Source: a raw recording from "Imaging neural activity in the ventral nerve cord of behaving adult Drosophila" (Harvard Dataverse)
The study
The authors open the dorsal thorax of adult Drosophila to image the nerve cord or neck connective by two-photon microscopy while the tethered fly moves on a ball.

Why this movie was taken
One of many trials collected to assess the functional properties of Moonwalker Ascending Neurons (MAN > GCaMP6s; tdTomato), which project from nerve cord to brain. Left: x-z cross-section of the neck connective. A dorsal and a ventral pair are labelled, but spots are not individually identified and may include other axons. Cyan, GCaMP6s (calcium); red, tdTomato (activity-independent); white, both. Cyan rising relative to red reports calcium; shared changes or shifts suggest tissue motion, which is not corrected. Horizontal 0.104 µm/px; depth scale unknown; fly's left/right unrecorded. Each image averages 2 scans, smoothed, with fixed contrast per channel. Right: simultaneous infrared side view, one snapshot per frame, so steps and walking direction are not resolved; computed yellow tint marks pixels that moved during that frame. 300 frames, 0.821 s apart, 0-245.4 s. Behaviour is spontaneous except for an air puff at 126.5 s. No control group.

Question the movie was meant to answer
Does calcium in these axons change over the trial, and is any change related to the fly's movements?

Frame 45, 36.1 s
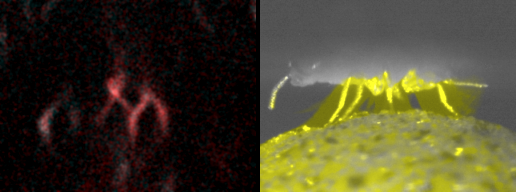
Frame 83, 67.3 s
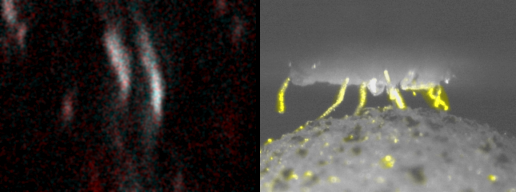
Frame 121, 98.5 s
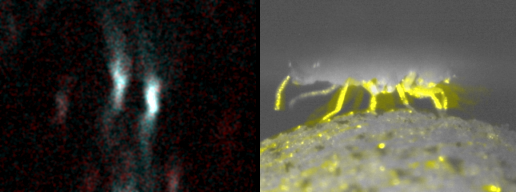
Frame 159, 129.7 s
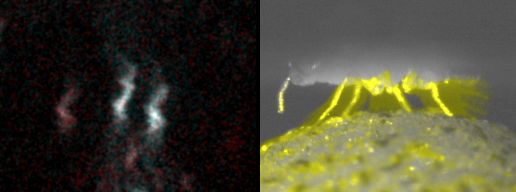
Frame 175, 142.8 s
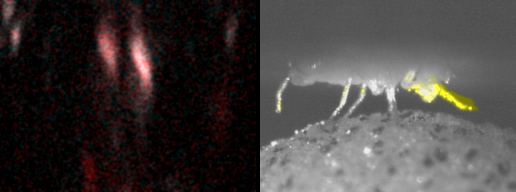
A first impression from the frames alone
Equally vigorous walking bouts either recruit the axons or leave them silent. Frames: bouts starting near 45.1, 147.7 and 178.9 s load GCaMP in both axons within about 1-2 s. Bouts near 34.5-37, 115-117, 156-165, 193-195 and 220-222 s leave them tdTomato-dominant although the ball moves as much or more. Recruited and unrecruited bouts follow each other within about 10 s (192.9 versus 199.5 s). The preceding stand is of similar length in both cases (about 5-6 s before 34.5 and 45.1 s, a few seconds before 156.0 and 178.9 s), so recovery time does not explain it. Known: MAN activity was linked more to ball pushing and backward walking than to forward walking. Inference: the axons report direction, a particular action or a state, not vigour.

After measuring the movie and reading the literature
Some movement bouts leave these neck axons silent
In this one fly, calcium in a pair of nerve fibres in the neck rose in 9 of 16 movement bouts that began from a low level and stayed flat in 6, which fits, but does not test, the published idea that these fibres signal pushing on the ball rather than walking as such.

Not tested, and the main gap: what the fly does in the two kinds of bout. One snapshot per 0.82 s cannot show a push or, in most fast frames, the direction of walking. A crude push measure, ball height, showed no relation to calcium.

What is seen is simple. The pair of axons that dominates this neck cross-section was recruited in 9 of 16 movement bouts that began from a low level and stayed flat in 6. The bouts at 34.5, 114.9, 192.9 and 219.2 s, and the first eight seconds at 156.0 s, were flat; those at 45.2, 126.4 (air puff), 148.6, 179.0 and 199.5 s loaded. Only green changed. Red, a lateral reference spot and a mask drawn from red alone argue against tissue motion, and both axons agreed (r = 0.986). Each image averages two scans, which splits or smears moving axons but changes both colours alike, so averaging cannot make green rise alone. Green saturates in few frames (22 of 300), and that would only hide rises. The stills first listed were excerpts; the count here uses all 300 frames.

The premise of equal vigour needs narrowing. In this fly silent bouts had more ball motion (AUC 0.90 for lower motion predicting recruitment), and only 1 of 9 recruited bouts reached the silent range. This did not repeat at bout level in the other three flies. Frame by frame, more ball motion went with less calcium drive in four of four, but partly because of frames at bout edges: without them it held in two of four. Recovery time is not excluded either: rises tended to be larger after longer stands here (rho 0.48, p = 0.059), though not in the others. Direction, where it could be tracked, had no effect.

Silent bouts appear in all three other movies, but in small numbers (1 of 12, 2 of 7, 3 of 11), and fly 2 recruits in nearly every bout. The claim is therefore about this fly.

The source paper says these neurons' events accompany six-leg pushes. The later survey, PMC10076225, gives the same line stronger pushing and backward-walking signals than forward-walking signals, and notes that forward walking often co-occurs with pushing. Bouts with and without activity follow from that. A particular action is the likeliest reading, at little better than even odds; pushing as that action is inferred from print, not measured. What is left as new is a bout count in one animal. The raw ball velocities with scored pushes would settle it.

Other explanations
1. Walking direction (forward silent, backward recruited), about 0.15. For: MAN encoding of backward walking. Against: drive unrelated to sign of displacement in 55 trackable frames (rho -0.04, p = 0.80). Most silent frames are untrackable, so this is open, not refuted.
2. Inverse speed (slow or stop-start movement loads, fast does not), about 0.15. For: AUC 0.90 in this fly; interior-frame rho -0.41 (p 0.013) main and -0.23 (p 0.013) fly5. Against: interior -0.20 (p 0.075) fly2 and -0.10 (p 0.27) fly4; no bout-level effect in the other flies; the 148.6 s exception. Tint is not calibrated speed.
3. Recovery or internal state, about 0.12. For: rho 0.48 with stand (p 0.059) in this fly; the bouts after the two 8.2 s stands both recruit. Against: 0.13, -0.24, 0.09 in the others (all p >0.6); stands as short as 1.6 s precede both kinds; 192.9 and 199.5 s differ within 7 s.
4. Tissue motion, focus or averaging artefact, under 0.03: red, reference spot and mask tests.

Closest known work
Nearest: PMC10076225 (opened at passages): MANs show prominent pushing and backward-walking encoding, weaker forward-walking encoding, and forward walking often co-occurs with pushing. Same: activity follows the action, not walking in general. Differs: classified behaviour averaged over recordings; no bout-by-bout split in the passages read.
PMC6197219 (opened, source): same line and preparation; dMAN events linked to pushing. Differs: event-triggered, no account of bouts without activity.
Left as new: only the bout count in one fly (6 of 16 silent), which these results would predict.
PMC10168698, PMC6395010 (hits, not opened): brain-wide activity with walking, contrast only.

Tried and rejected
Ball displacement by patch matching: valid on still frames (100% matched, median |dx| 0-1 px) but only about 21-36% of moving frames trackable; sign unrelated to drive. Trackable frames have more drive in main and fly4, not in fly2 (0.192 against 0.233, p 0.52) or fly5 (p 0.33).
Ball-edge height and blur anisotropy: no consistent relation to drive; edge height p = 0.031 in fly4 only, one of many tests; noisy even when still.
Ball motion against the ratio itself rather than its drive: weakly negative in three movies, +0.11 in fly5.
Full-tint frames only (>90% moving is near-saturated): -0.28 (p 0.013) main; -0.16, -0.03, -0.15 elsewhere, p 0.06-0.70.
Leg tint also correlates negatively with drive (-0.25 to -0.34 in 4 of 4; interior p 0.006-0.075), so the relation is not specific to the ball.
Fraction of ball pixels moved saturates near 0.97 and cannot rank vigour.
Withdrawn: recruitment starting in low-motion frames (onset AUC 0.54).

